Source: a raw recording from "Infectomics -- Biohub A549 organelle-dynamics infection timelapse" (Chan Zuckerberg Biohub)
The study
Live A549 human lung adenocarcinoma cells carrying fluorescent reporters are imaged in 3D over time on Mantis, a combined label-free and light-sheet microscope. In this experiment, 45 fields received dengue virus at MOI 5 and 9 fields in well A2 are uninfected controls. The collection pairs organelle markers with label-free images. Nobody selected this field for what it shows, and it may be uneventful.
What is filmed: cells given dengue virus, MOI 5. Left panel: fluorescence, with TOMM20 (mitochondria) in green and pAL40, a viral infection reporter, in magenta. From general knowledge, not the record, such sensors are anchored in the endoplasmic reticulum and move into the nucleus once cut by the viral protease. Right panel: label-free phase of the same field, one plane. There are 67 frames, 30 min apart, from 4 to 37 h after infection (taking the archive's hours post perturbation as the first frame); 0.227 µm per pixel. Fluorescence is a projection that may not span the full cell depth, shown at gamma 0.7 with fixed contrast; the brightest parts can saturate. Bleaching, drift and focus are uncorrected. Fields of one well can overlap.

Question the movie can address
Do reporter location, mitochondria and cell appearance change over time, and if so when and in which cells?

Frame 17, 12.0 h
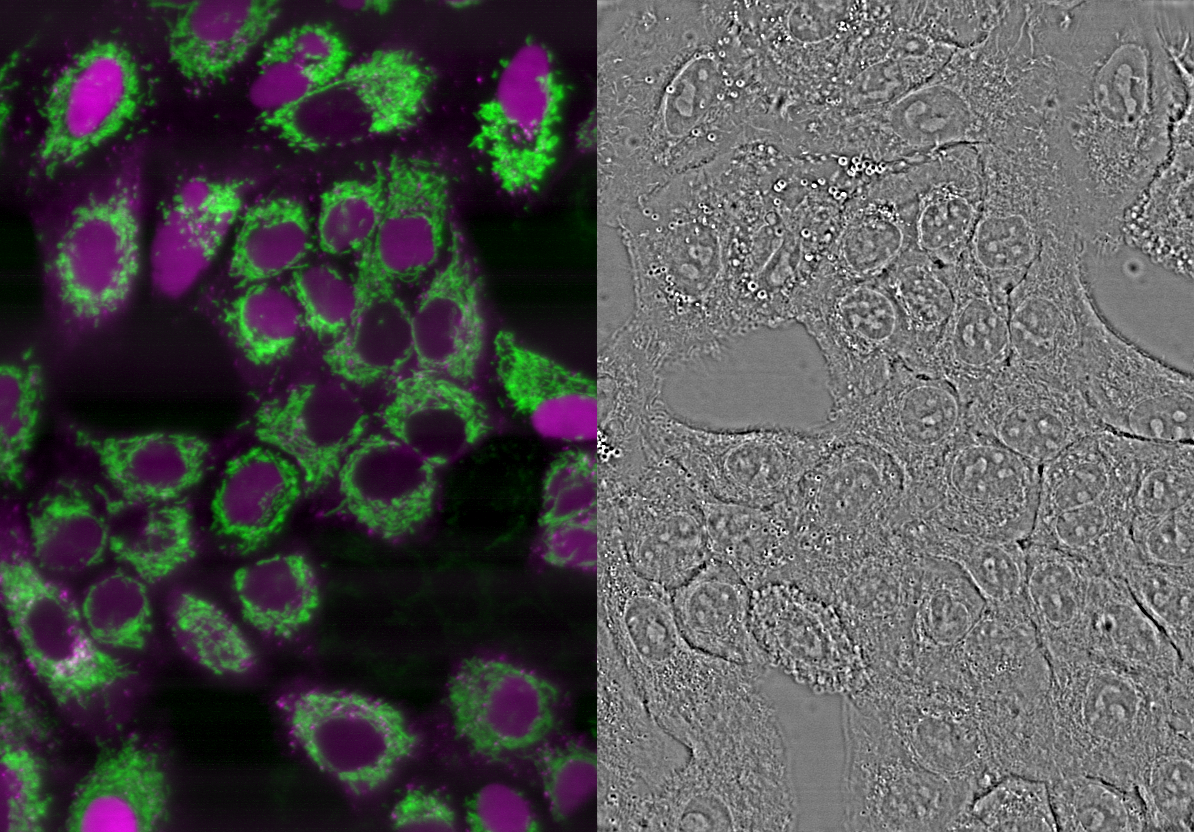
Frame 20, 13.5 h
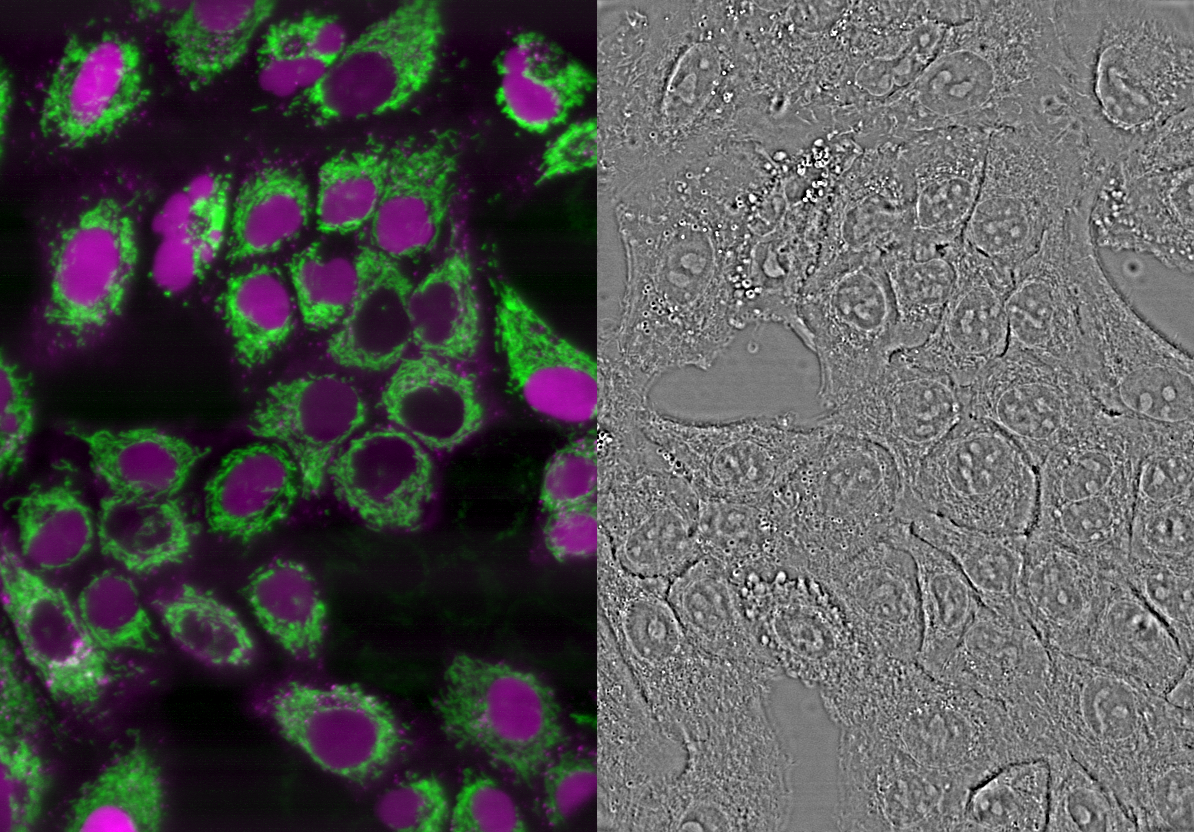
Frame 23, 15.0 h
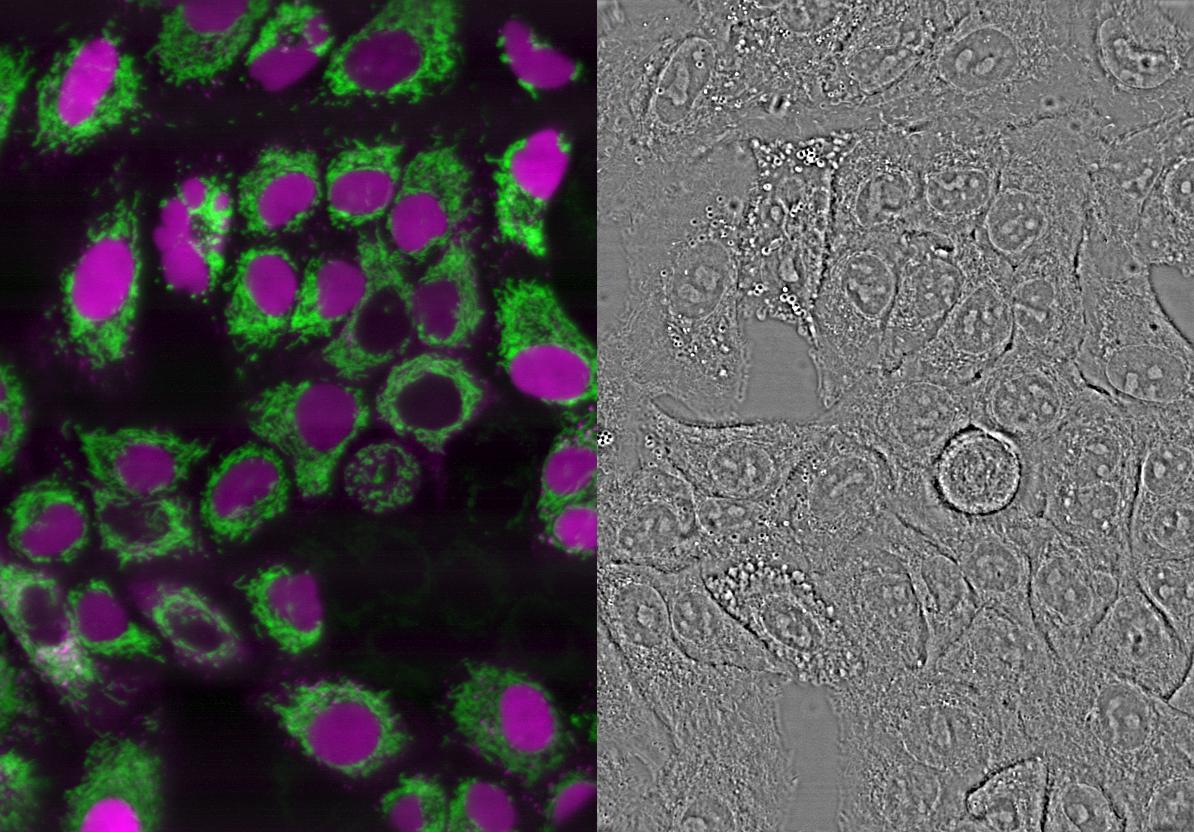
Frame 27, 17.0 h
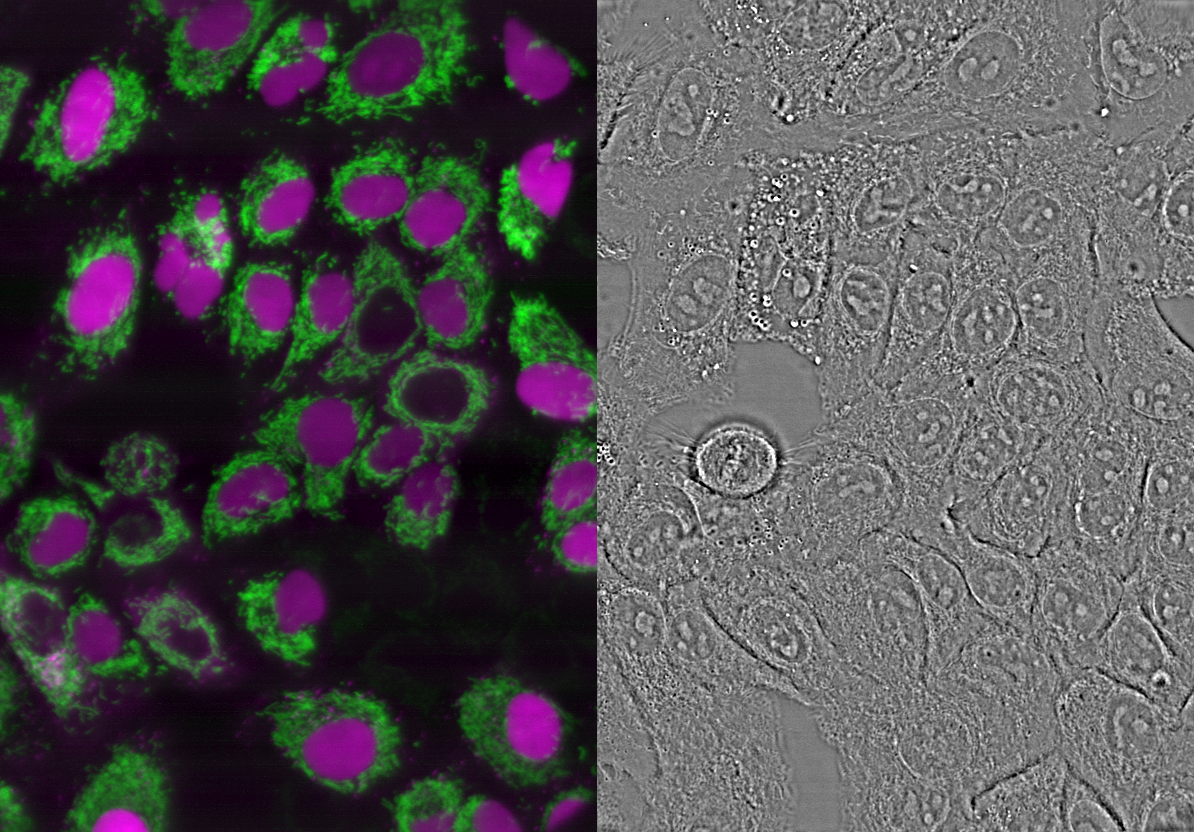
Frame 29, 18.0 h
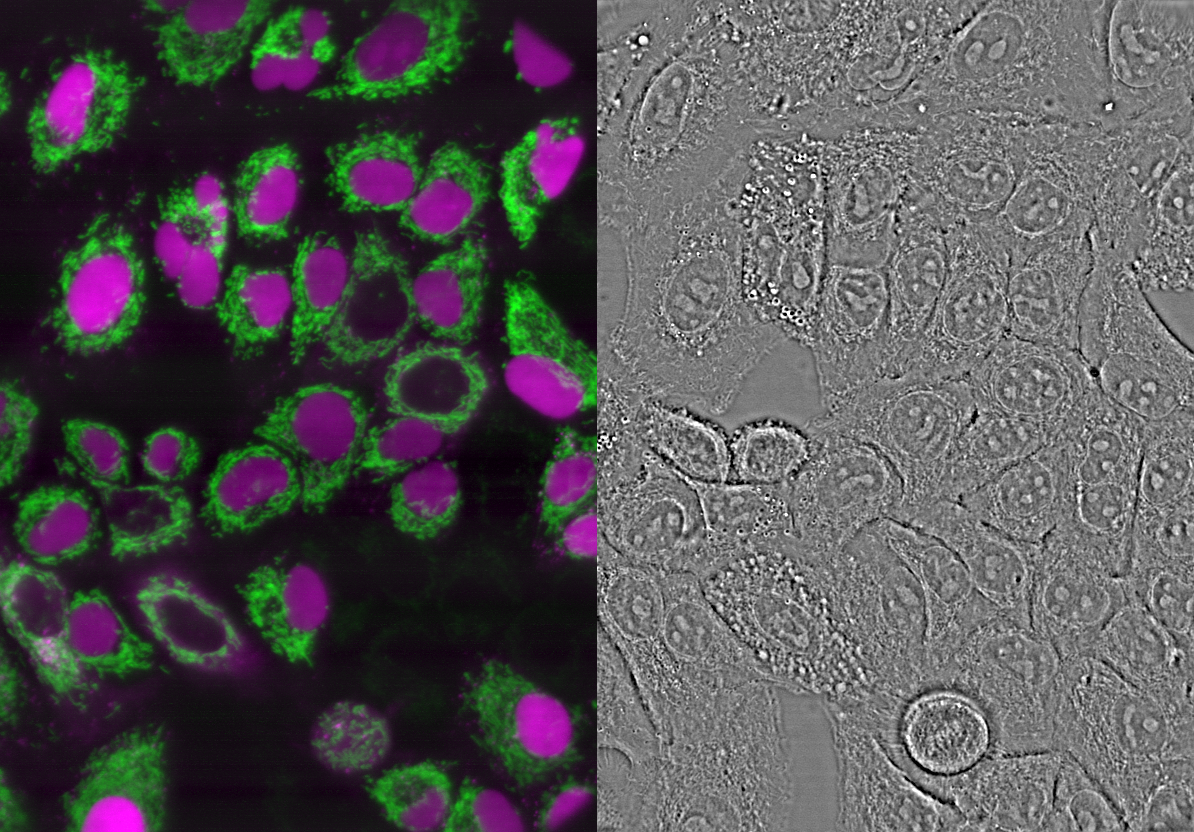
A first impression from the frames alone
A repeatedly blebbing or vesiculating cell keeps its sensor uncut, then divides and survives. Frames: the elongated cell with a beaded margin and mitochondria crowded over its nucleus at 12 to 16 h appears continuous with the dark-nucleus ring cell of 18 to 20 h, the cell with clear cytoplasmic reporter at 22 to 29 h, and the pair dividing at about 30 h. The notes treat these stages separately. It smooths and re-beads, its immediate neighbour dies at about 19 h, and its daughters remain dark to 37 h with visible reporter outside the nucleus. Because the sensor is present, darkness here cannot be blamed simply on lack of expression. Inference: the beading is a recoverable state unrelated to visible cleavage, and the cell may be uninfected, protected or carrying protease below the sensor threshold.

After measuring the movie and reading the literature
A beaded cell smooths out, divides, stays sensor-negative
In a dish given dengue virus, one cell with a bubbly outline lost, regained and lost the bubbles, then divided into two cells that lasted to the end, and its infection sensor stayed unswitched, while two of three measured neighbours switched theirs on and the third died with its sensor unswitched.

Infection status and the nature of the beads could not be tested: there is no viral stain and only one phase plane. What follows is one cell in one movie.

A cell near the lower left of this dengue-exposed field has a margin studded with bright beads. Following it through every frame shows that it is the same cell later seen with a dark nucleus and dividing. It is beaded until about 16 h, smooth at 17-17.5 h, beaded again at 18-18.5 h and smooth from 19.5 h. It rounds at 29.5 h, and both daughters remain at 37 h.

Bead-scale texture around its nucleus falls 23%, then rises 39%. Reference regions change less, though one dips about 11% and the whole field rises about 5% at the re-beading frame. Frame shifts of 7 and 5 px coincide with the re-beading and final smoothing; a similar shift at 16 h left the beads in place. A change of plane or cell height is therefore a live rival, about one in four. Surface blebbing remains the likeliest reading, by inference.

The sensor stays uncut: nuclear to perinuclear ratio 0.34-0.71 at 16 of 18 times, the other two when mitochondria lie over the nucleus, and at most 0.78 at 13 of 14 daughter points, with one unexplained value of 1.04. Two neighbours rise to 27 and 11. Perinuclear reporter falls from 21 to 10, as in two uninfected fields, so lack of expression does not explain the darkness. The projection adds cytoplasm to the nuclear reading and may miss depth, but it shows nuclear signal clearly in neighbours in the same frames, so it is unlikely to hide it here.

Two findings narrow the first interpretation. Similar beads occur in one sensor-positive cell and after one uninfected division: this agrees that beading is not tied to cleavage, but is three cases without statistics. And the neighbour that dies at 19 h was also uncut, at 6 of 6 times, so a dark sensor does not by itself mean protection.

Other dark cells with reporter are seen in A3 and B4 and faintly in B2; their fraction is not established. The simplest reading is a cell never productively infected that blebbed for unrelated reasons. Protection, or protease below threshold, cannot be separated from it.

There is no source paper. The nearest opened work, PMC9640912, shows nuclear entry in infected cells and none in mock; PMC12336820 shows cleavage depending on ER location and motif. Only this single-cell history is left as new.

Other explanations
(a) Focus or plane change, or cell height change, rather than beads forming and vanishing. For: one phase plane; frame shifts at f28-29 and f31-32; whole-field texture up about 5% at f29; mitochondria over the nucleus at f27-28 and f32 but not f29-31, as a changed plane or cell shape would give. Against: reference changes are smaller, nuclear outline stays sharp, a 6.2 px shift left the beads in place. About 25%.
(b) Vacuoles or lipid droplets. For: round and bright. Against: whole-cell loss and return in 30-60 min; a granular cell in the field keeps its granules. About 15%.
(c) Infected, but protease below the threshold or the sensor cut inefficiently. For: an equally uncut neighbour died; ER location and motif alter cleavage (PMC12336820). Against: division, flat ratio, daughters alive. About 20%.
(d) Interferon-protected bystander. No direct evidence; cannot be separated from simply uninfected; overlaps the best explanation. About 15%.
(e) Different cells strung together: excluded by tracking.
(f) Reporter not expressed: excluded.

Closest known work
Nearest opened: PMC9640912 (passages), live imaging of an ER-anchored dengue reporter in U2OS; infected cells gain nuclear signal, mock cells do not. Same sensor principle. Left as new: only the one-cell history of beading, division and dark daughters, which the passages read do not describe.
PMC12336820 (passages opened): same reporter family; translocation from about 12 h; ER subdomain and motif alter cleavage, which supports the insensitive-sensor rival. No fate of uncut cells in the passages read.
PMC10778383 (not opened, abstract): a subset of HT1080 cells forms blebs when induced; no virus.
PMC4773234 (not opened, abstract): spontaneous blebbing of living mesenchymal precursors; different cells, migration setting.
PMC3817122 (not opened, listing): IFIT3 protection in dengue-infected A549; protection possible, not tested here.

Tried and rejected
Automatic counting from mitochondrial 'holes': finds positives, and none in controls, but marks gaps and marks some cells twice. Raw marks at f50, dark-with-reporter / positive: A4 6/27, A3 5/32, B2 2/24, B4 8/20, so no fraction of cells is given; the control medians carry the same contamination. Ratio rise at f13-16 read as partial cleavage: rejected, green rises over the nucleus too. Whole-field focus as the full cause: weakened by reference boxes, not excluded, given the frame shifts. A 'sister that turned positive': the two adjoin at f1, but no shared division was filmed. The earlier statement that reference regions show no dip and return was too strong and is corrected.

